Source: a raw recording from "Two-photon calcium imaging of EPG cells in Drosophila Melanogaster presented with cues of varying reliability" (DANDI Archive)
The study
The authors image EPG neurons, the head-direction (compass) cells of the Drosophila central complex, in head-fixed flies walking on an air-supported ball. They ask how the reliability of cues (a visual stripe, wind or both) shapes the head-direction signal, and how cues are combined and learned.

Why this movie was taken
It is one of many recordings in the collection, not chosen for what it shows. Adult female fly 63 (60D05/GCaMP7f) is shown a bright stripe rotating in open loop, independent of her turns; its speed, direction and position are not in the file. GCaMP7f brightens with calcium, a proxy for activity. The protocerebral bridge, a row of glomeruli in which each half maps the full circle of directions, runs across the frame. Top: fluorescence, mean of 12 planes. Bottom: rise above each pixel's 20th percentile, more smoothed; leftover brain movement also shows there. 138 frames, 0 to 29.88 s, about 0.22 s apart, each averaging two volumes; in-plane motion corrected, bleaching not. Scale not recorded; the view is rotated and may be mirrored. Recorded cumulative heading: 0 degrees until 1 s, then mostly negative turning to -538 at 23 s and -493 at 27 s.

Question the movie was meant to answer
Where along the bridge is EPG activity, and does its position or strength change while the stripe rotates and the fly turns?

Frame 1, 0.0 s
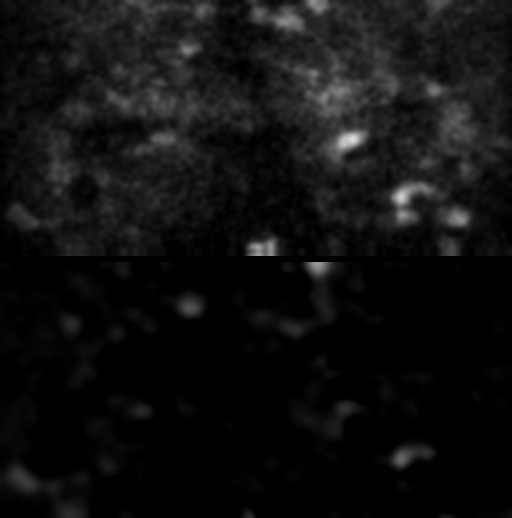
The EPG neurons are the fly's compass cells. Each has dendrites in one wedge of the ellipsoid body and sends an axon to one glomerulus of the protocerebral bridge. In other work, recurrent excitation and broad inhibition confine their activity to one bump on the ring, which appears in the bridge as two matching peaks, one per half. Turning signals carried by PEN neurons push the bump as the fly rotates, while visual ring neurons, which inhibit EPGs, tie it to landmarks. Here the stripe rotates regardless of her turns, so self-motion and vision can disagree, and the bump may follow either, compromise or weaken.

At the start, she has not yet turned, and the EPG population shows no clear pair of peaks. The GCaMP7f signal forms a dim, patchy band arching across both halves, probably the bridge neuropil. The brightest compact spots, below the band in one half, show only partial or little rise above their own baseline, so much of their brightness is probably standing fluorescence, perhaps from cell bodies or neurites, rather than a bump. The rises are small and scattered without matching partners; weak activity while she stands still is plausible, but noise and residual brain movement could look similar.

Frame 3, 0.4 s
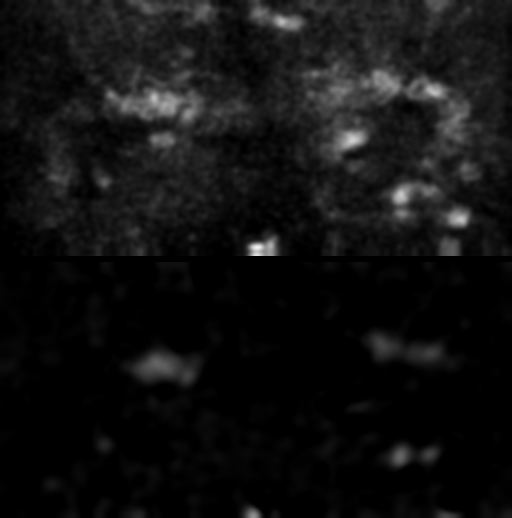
EPG activity now appears as a pair of peaks, the bridge's version of a compass bump. Calcium rises along a stretch near the middle of one half and in two adjoining patches partway along the other. Both rises are faint at 0.2 s and stronger at 0.4 s in the same places, so the bump gains strength without visibly moving. Growing together in both halves fits EPGs from neighbouring ellipsoid body wedges, which project to both sides, being recruited as one group.

Recorded heading is still zero, so turning input is unlikely to drive this. The stripe, forward walking or arousal could; the recording cannot separate them.

The scattered rises at 0.0 s vanish by 0.2 s as the band sharpens, so they were probably brain movement rather than weak activity, and the bump may already have existed but been out of register. The compact spots below the bridge hold their place, consistent with standing fluorescence outside the compass map.

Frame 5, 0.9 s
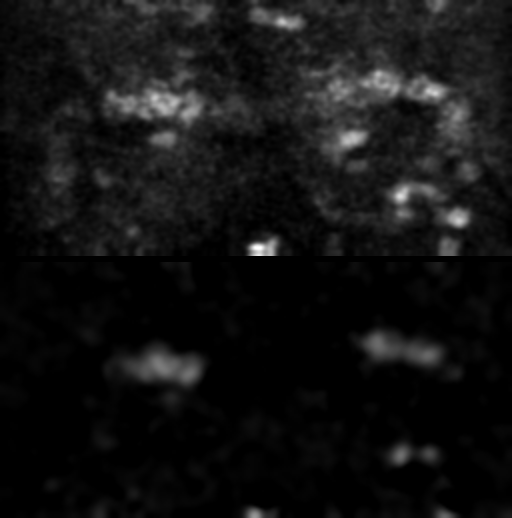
The EPG network is holding its bump in place while strengthening it. From 0.4 to 0.9 s the GCaMP7f rise nearly doubles in both bridge halves over the same glomerular stretches, with faint spread at their edges, although the peaks are still weak. In one half, the patch nearest the midline gains first, at 0.7 s, and the rest catches up. In other work, a turning bump shifts both peaks the same way along the bridge. Here both edges of each peak gain, including the midline-side edge in both halves, which means opposite directions, so this looks like growth or slight broadening rather than rotation.

Recorded heading is still zero, so a stationary bump fits the absence of a turning signal. Recurrent excitation probably sustains it, and calcium accumulating in GCaMP7f could account for part of the slow rise. If the stripe is already rotating, it has not visibly dragged the bump yet, but half a second may be too short to tell.

The paired spots below the bridge stay steadily above their baseline, so purely constant fluorescence does not explain them; bleaching or later brain movement might.

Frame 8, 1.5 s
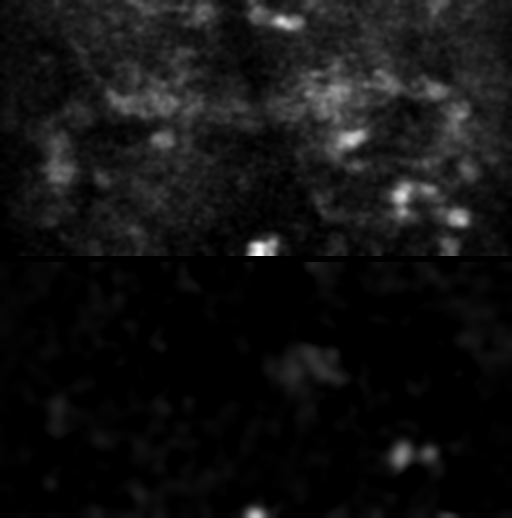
The compass bump leaves its old position and probably re-forms, weakly, elsewhere on the map. EPG calcium in both bridge halves falls together: reduced at 1.1 s, almost gone at 1.3 s. By 1.5 s GCaMP7f rises faintly in the midline end of one half and, more weakly, at the outer end of the other. Each new patch lies a similar distance in the same direction along the bridge from its old peak, the pattern expected when one bump rotates around the ellipsoid body.

Recorded turning begins around 1 s, so PEN input may be pushing the bump, but the rotating stripe could equally pull it. The shift seems to span a large part of each half's map, probably more than her average turning rate would produce this quickly. Whether activity slid through intermediate glomeruli or collapsed and jumped is unclear, since lingering calcium blurs the transition; conflicting cues might explain the weakness.

The spots below the bridge persist throughout, so their signal does not follow the bump.

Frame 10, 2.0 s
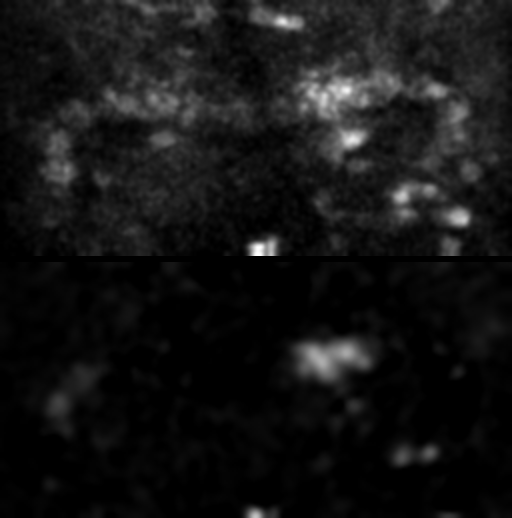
The EPG network rebuilds a clear bump at its new place on the compass map, supporting the relocation suggested at 1.5 s. GCaMP7f rises together in the two halves by 1.7 s, at the midline end of one and the outer end of the other. By 2.0 s the midline-end peak is much stronger and splits into two patches. Recurrent excitation is probably amplifying this group of EPGs; indicator accumulation may add to the rise. The weaker outer peak could reflect labelling or depth.

Both peaks also creep the same way along the bridge: the midline-end peak spreads outward as its midline edge fades, and the outer peak extends inward. The spots below the bridge stay put, so slow bump rotation fits better than brain movement. This drift runs opposite to the shift I described at 1.5 s. Because each half covers a full circle, that jump could equally have wrapped around the map's end, leaving its direction unresolved. Turning and stripe motion both remain possible drivers.

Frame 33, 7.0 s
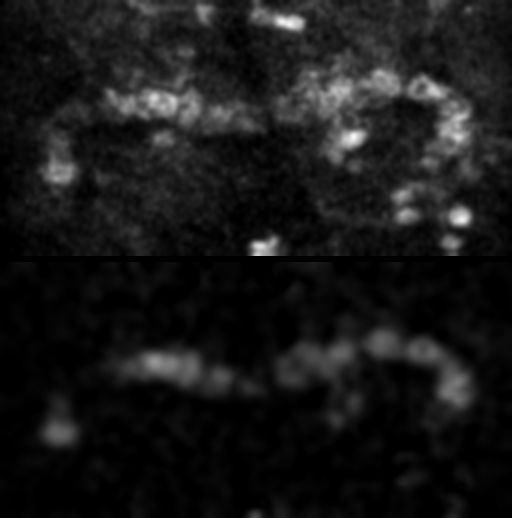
The EPG network now strengthens its bump about threefold over the first one and moves it repeatedly between two places on the compass map, so the early relocation was no one-off. By 2.4 s calcium has returned to mid-half on one side and the mid-to-outer glomeruli of the other, far brighter than at 0.9 s, and it stays strong afterwards. Recorded turning has begun by then, so a walking-related gain in EPG activity is plausible; other work finds a larger bump at higher turning speed (PMC9729112).

That pair is active again at 5.0 s. By 5.5 s the first half's outer tip and the second half's midline end have taken over, and the original pair returns by 6.1 s, about as strong as one cycle earlier, holding until 6.8 s. At 7.0 s both sets glow weakly together, as they did at 5.2 s, about 1.8 s earlier.

Around 3.9 and 5.7 s both peaks creep the same way along the bridge, and the second half lights its in-between glomeruli, which favours a bump circling and wrapping around the map's ends. The long hold and overlapping switches instead suggest jumping, though lingering calcium and frame averaging could blur a fast sweep. Her average turning of roughly 25 degrees per second is too slow for full circling unless she turns in bursts; the stripe may be driving it.

The paired spots below the bridge have lost their rise, suggesting bleaching or brain movement.

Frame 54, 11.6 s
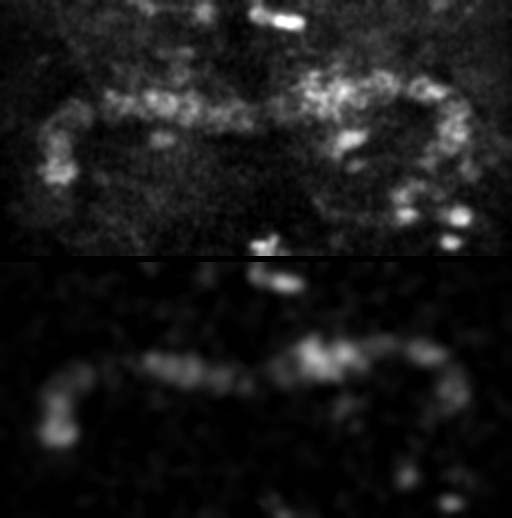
The EPG bump is still cycling between the same two places on the compass map, now with better evidence that it circles rather than jumps. From 10.0 to 10.5 s calcium holds almost still, mid-half on one side and in the mid-to-outer glomeruli of the other, in sharp, strong peaks. At 10.9 s the remnants lie further along the bridge in the same direction in both halves, as new activity appears at the first half's outer tip and the second's midline end. By 11.6 s that pair spreads onward the same way while the original places faintly relight.

The cycle takes about 1.9 s. If each cycle is a full lap, the two or more since 7.0 s would alone exceed her recorded net turning to 23 s, so self-motion is an unlikely driver unless brief reversals or a high gain hide it. The stripe is a plausible alternative.

The early pair of spots below the bridge does not recover together: one stays dim and the other returns only partly. Other compact spots nearby, dark in the rise at the start, have brightened instead. Slow brain movement through the imaging depth fits this exchange better than bleaching alone or a compass signal.

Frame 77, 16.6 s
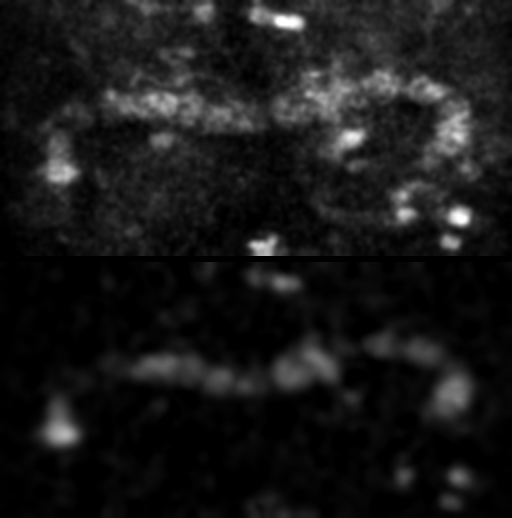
The EPG network keeps cycling its bump, and this lap, again about 2 s, strengthens the case for one-way circling. From 14.8 to 15.3 s calcium builds at one half's outer tip and the other's midline end, with both peaks edging the same way along the bridge. By 15.7 s the mid-half and mid-to-outer glomeruli have taken over, and they hold until 16.4 s. At 16.6 s each half glows weakly at both ends, with fading activity between, as expected if the bump is wrapping around the map.

The motion is uneven: strong activity lingers at two places, with quick changes between them. A steadily turning stripe alone should give a steadier drift, so recurrent connections or learned visual inhibition may favour certain positions; stepped stripe motion or bursts of turning could also do it. The weak glow could be genuine weakening or two positions averaged together. Peaks remain strong, so neither bleaching nor cue conflict has visibly eroded the bump.

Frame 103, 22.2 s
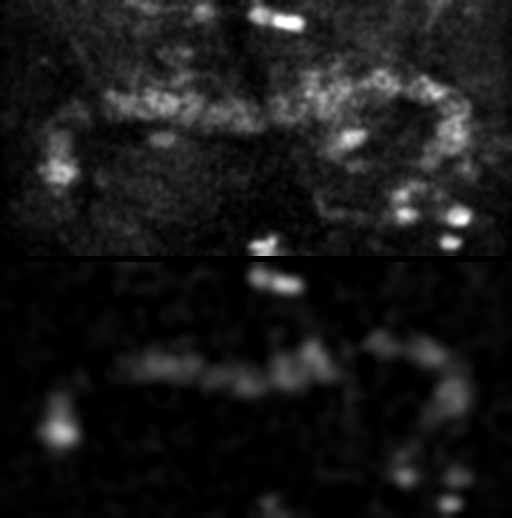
The EPG network keeps cycling its bump at the same pace and without obvious loss of strength, but only one of the two handovers clearly shows a direction here. At 20.3 s activity in one half moves from mid-half toward the midline, then by 20.5 s reappears at its outer tip as the other half shifts to its midline end, as before. Until 20.9 s the outer-tip activity extends slightly inward. The return is different: at 21.2 s the glomeruli between the two places stay almost dark in the second half, and the pattern along the bridge closely resembles that at 20.3 s. By 21.4 s the mid-half and mid-to-outer glomeruli are strongly active, holding until about 22.0 s. At 22.2 s calcium is weak and split again, matching 16.6 s, about three cycles later.

So the bump could have jumped back, swung back the way it came, or crossed the gap too fast to be caught; earlier laps lit the in-between glomeruli more clearly. During these laps the mid-half resting place also lies a little further along the map.

The 1.9 s period, if each cycle is one lap, means roughly 190 degrees per second, far above her average turning. Such regularity makes the turning bursts I suggested earlier unlikely and favours the stripe, although its motion is unrecorded. The handover weakness fits a fast passage blurred by averaging or a transiently weakened bump.

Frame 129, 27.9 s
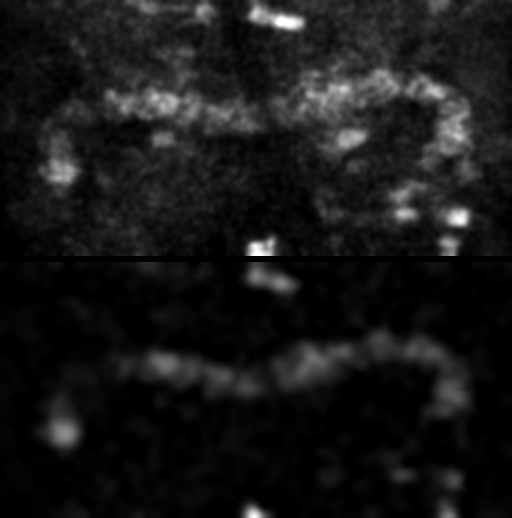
The EPG network keeps cycling its bump with the same period of about 1.9 s and strong peaks, and here the signs of one-way circling return. GCaMP7f is weakly spread along both halves at 26.0 s and again at 27.9 s, as at 22.2 s. Between these, activity fills one half's outer tip and the other's midline end from 26.2 to 26.6 s, creeping the same way along the bridge in both halves. At 26.8 s the second half's in-between glomeruli are lit during the handover, and the mid-half and mid-to-outer places are active from 27.0 to 27.7 s.

Within that hold the bump hardly moves. One half's centre of activity stays put, and the other's edges outward by only a small fraction of a glomerulus while its brightest patch switches back and forth. The bump therefore probably dwells there, and 190 degrees per second is only a lap average.

Her recorded heading reverses slightly, from -538 at 23 s to -493 at 27 s, yet the bump neither reverses nor visibly slows. That further weakens self-motion as the driver and favours the stripe, probably acting through visual ring-neuron inhibition that overrides PEN input.

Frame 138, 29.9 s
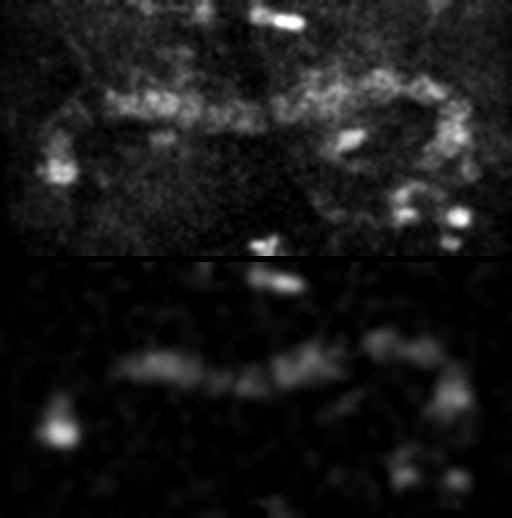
The EPG network completes one more cycle of about 1.9 s, and the recording ends with the bump passing around the ends of its map. From 28.4 to 28.6 s, activity at one half's outer tip spreads inward while the other half's midline peak extends outward, the same direction along the bridge. By 28.8 s the mid-half and mid-to-outer glomeruli have taken over, and they stay strong through 29.7 s. At 29.9 s GCaMP7f is weak in both new and old places, as at 27.9 s.

During the hold the bump again shows little net movement: at 29.7 s the outermost glomeruli gain slightly, but the brightest patch has moved back inward. The bump probably dwells at favoured positions, with most of its visible creep at the outer tip and midline end.

Across the movie, the bump's position changes repeatedly, while its strength rises early and then mainly dips at handovers. The regular rhythm, despite uneven turning, makes the stripe the likeliest driver, but its unrecorded position leaves this an inference.

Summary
EPG neurons carry the fly's heading estimate as one activity bump, seen in the bridge as matching calcium peaks in both halves. Other work shows that recurrent excitation sustains it, PEN neurons turn it and visual ring neurons anchor it. Here no clear bump was visible at 0.0 s. A weak one formed by 0.4 s, vanished by 1.3 s and reappeared elsewhere at 1.5 s. From about 2.4 s it was strong. In the mid-half glomeruli, one weak pulse near 0.8 s is followed by fifteen strong ones about 1.9 s apart to the end. The 1.5 s shift therefore probably belongs to this rhythm rather than to turning-driven PEN input. The two halves moved together throughout. Activity lingered at two places, crept the same way along the bridge mainly while at the outer tip and midline end, and was dim and spread at handovers (7.0, 22.2, 29.9 s). The stripe is the likeliest driver.

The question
The movie answers this partly. It shows clearly where activity lies: alternately in the mid-half glomeruli of one side with the mid-to-outer glomeruli of the other, and in the first half's outer tip with the second's midline end. Position changes clearly and repeatedly, best seen at 10.0–11.6, 14.8–16.6 and 26.2–27.9 s. Strength roughly triples from the first weak pulse to the second (0.9–2.8 s), then changes little apart from handover dips and modest lap-to-lap variation; the display clips the brightest glomeruli, so peak differences may be hidden. The steady rhythm ignores the heading reversal between 23 and 27 s. In another recording of this fly under a rotating stripe, the same two places alternated every 1.94 s while she did not turn for about 22 s, and the creep ran the opposite way. Turning is therefore not needed for the rhythm, and opposite stripe directions would explain the difference. Without stripe position, tracking cannot be proved. One-way circling is likely, but from about 17 to 21 s the return handovers leave the in-between glomeruli nearly dark, so jumping or swinging back is not excluded.

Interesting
1. The bump lingers and then switches quickly. The mid-half places are active for about 60% of each cycle, with little net drift while they hold. Favoured positions could reflect uneven learned ring-neuron inhibition, but stepped stripe motion or uneven labelling could look similar. I am fairly sure of the dwell and unsure of its cause. Faster imaging with logged, constant stripe speed, at several speeds, would test this and settle whether every lap circles.

2. The first pulse is much weaker than the rest, and strength rises after recorded turning begins. In the other recording of this fly, strength rose three- to fourfold when she started turning at about 22 s, with almost no change in pace. A movement-related gain in EPG activity fits both, and bump amplitude is known to grow with turning speed (PMC9729112). Arousal remains possible. Confidence is moderate. Repeated trials with logged walking onset would separate these.

3. If each cycle is one lap, the bump averages about 190 degrees per second for about 15 laps without lasting loss of strength. Vision may therefore override conflicting self-motion very strongly. I am sure of the rhythm, fairly sure that it is visual, and less sure that every lap is complete. Varying stripe speed and contrast, or silencing ring neurons, should show when following fails.

